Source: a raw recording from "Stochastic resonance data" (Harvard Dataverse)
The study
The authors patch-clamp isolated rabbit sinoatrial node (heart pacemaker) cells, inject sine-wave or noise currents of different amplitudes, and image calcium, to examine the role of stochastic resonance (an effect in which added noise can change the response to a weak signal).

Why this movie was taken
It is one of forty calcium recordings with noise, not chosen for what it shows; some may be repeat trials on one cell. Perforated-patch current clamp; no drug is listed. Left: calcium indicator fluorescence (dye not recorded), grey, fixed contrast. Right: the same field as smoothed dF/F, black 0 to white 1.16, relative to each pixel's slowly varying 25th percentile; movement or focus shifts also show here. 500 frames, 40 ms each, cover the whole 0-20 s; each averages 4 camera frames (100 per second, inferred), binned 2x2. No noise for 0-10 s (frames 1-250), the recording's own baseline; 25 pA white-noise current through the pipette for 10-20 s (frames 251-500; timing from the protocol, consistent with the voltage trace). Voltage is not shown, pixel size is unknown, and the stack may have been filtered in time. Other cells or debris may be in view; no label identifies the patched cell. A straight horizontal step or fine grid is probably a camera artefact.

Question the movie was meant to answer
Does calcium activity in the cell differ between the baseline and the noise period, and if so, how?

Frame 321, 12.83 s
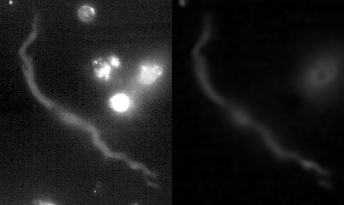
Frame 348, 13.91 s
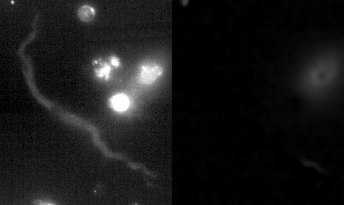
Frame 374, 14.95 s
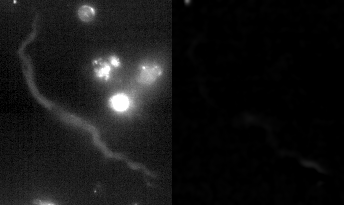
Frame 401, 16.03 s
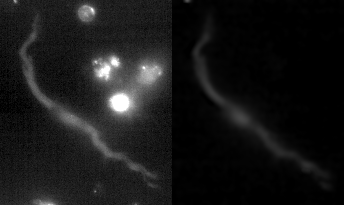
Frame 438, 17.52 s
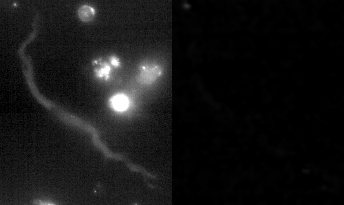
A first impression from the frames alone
Weak calcium rises shared along the cell that do not become beats during noise. Seen: near 14.07, 14.8, 15.1-15.4 and 17.4 s, distant parts of the cell brighten slightly together and fade without contraction. Baseline activity between beats is mostly separate patches, with shared rises mainly as ramps before beats; a partial exception at 5.65-5.85 s lights the upper arm and a weak string on the middle. Inference: brief noise-driven depolarisations may open some calcium channels or recruit many ryanodine-receptor clusters without a full action potential, giving a graded, subthreshold response. Such a response would show noise acting even when the cell does not fire.

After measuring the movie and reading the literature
Injected noise: weak, cell-wide calcium rises
While a noisy current was injected, one slowly beating rabbit pacemaker cell showed three clear, brief calcium rises of about 5% along its whole length that did not become beats, and other recordings often responded at the same moments, so the current probably drives them, although current and voltage could not be seen.

No voltage or current trace was available, so cause is inferred and mechanism is untested.

The thin cell in recording 590 beats rarely: at 0.44 and 8.06 s in baseline, then at 10.66, 12.38, 15.59 and 18.32 s in noise. Between noise-period beats, three of the reader's four rises are clear: at 14.07, 14.8 and 17.43 s the upper arm, middle and lower arm brighten together by about 5-6% and fade. The rise at 15.07 s is below the null, and that near 15.4 s is a plateau leading into the next beat. Beats are roughly fifty times larger.

Such rises are not demonstrably more numerous in noise: three in 5.3 s against two in 6.8 s (p=0.38). They are tighter. The two cell ends correlate at 0.44-0.52 in the long baseline windows and 0.72-0.83 in two noise intervals, but weakly or not in the other noise windows. The same mask on background shows little. Frame averaging limits 'together' to 40 ms but cannot create end-to-end synchrony.

I then asked whether other recordings respond at the same times. At the three clear events they did in 9 of 10 testable cases. Near 14.0 s, 592 and 611 fire whole beats while 590, 617 and 588 give small rises; near 17.4 s, 590, 592, 611 and 588 rise but 617 does not. Rises are common in noise, so some matches are chance. Over all between-beat time, five recordings correlate at 0.305 in noise (p=0.0017) and 0.062 in baseline (p=0.09), with 0.5 s before beats removed; background does not correlate. Beats also coincide. Against this, the four 25 pA recordings alone give p=0.08, the test at 590's own events gives p=0.08, and some baseline tests are borderline. The likeliest reading is that one noise waveform was replayed and drives these cells to a beat or a fraction of one. Whether calcium enters through channels or comes from stores is unknown, and spontaneous release probably contributes.

The nearest paper, the source PMC13174630, reports that noise increases coupled subthreshold voltage-calcium fluctuations and enlarges local releases in dormant cells before their first action potential, with synchronised release in its model. Left as new are the same kind of rise between beats of one firing cell and the shared timing. Reliable timing under repeated noise is known in neurons (PMC3475656). This is a modest extension of a reported mechanism. If the waveform does repeat, noise responses in different cells of this deposit are not independent in time; overlaying deposited current and voltage would settle it.

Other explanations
1. Spontaneous local releases coinciding, or a failed pre-beat ramp: about 15% as the sole cause in 590. For: 2 baseline events, zero-lag baseline correlation, no significant excess in event number, 14.8-15.5 s running into a beat. Against: tighter end-to-end correlation, and timing shared across recordings that survives removal of 0.8 s before beats. Probably contributes to amplitude and patchiness in any case.
2. Illumination flicker or light from the neighbouring body: under 3%; shifted masks flat, background traces uncorrelated across recordings.
3. Movement or focus: about 3% for 14.07 and 14.8 s; higher for 17.43 s because the cell is slightly displaced, but 592, 611 and 588 rise then too.
4. Light spread from a bright middle, or frame averaging: under 5%; the two ends alone correlate at 0.72-0.83.
5. One travelling wave: under 3%; zero lag at 40 ms resolution, pixel size unknown.
6. Recordings of one cell: shapes differ clearly, and this would not by itself align timing within the noise period.
7. Channel entry versus store release: not separable here.

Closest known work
PMC13174630 (opened, nearest, the source paper): same preparation and stimulus; noise enlarges and synchronises subthreshold calcium. Differs: dormant cells before the first action potential; voltage-calcium correlation and release size. Left as new: the same kind of rise between beats of one firing cell, with segment correlation measured along it, and shared timing across recordings.
PMC8997967 (passages opened): Cav1.3 channels help synchronise local calcium releases in late diastole in mouse sinoatrial cells under beta-adrenergic drive. A plausible mechanism; differs in species, drug and no injected noise.
PMC3475656 (passages opened): one fluctuating current repeated in cortical neurons gives reliably timed spikes, dependent on amplitude and offset. Same principle as the shared timing; differs in cell type and has no calcium.
PMC5834212 (not opened, search abstract only): identical frozen noise in thalamic relay neurons.
PMC9780451 and PMC8063038 (not opened, search openings only): dormant sinoatrial cells, context.

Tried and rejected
Axial kymograph: normalisation failed at the cell ends and saturated; not used for numbers. A 3-sd threshold on the median trace found just 3.65 and 14.83 s, one in each period, so it shows no noise excess; I then used a segment-mean z with a circular-shift null, which also shows no significant excess in number. First mask of 588 picked a slowly wobbling halo and was redrawn; the new one is generous, so its within-cell correlation of 0.88 may be inflated by scattered light, but its background is flat. 610 dropped: beats throughout, beat detector failed. Event-triggered test on four 590 events: p=0.08. Shift tests on 250 frames have a smallest possible p of 0.0042 and many pairs were tested without correction.

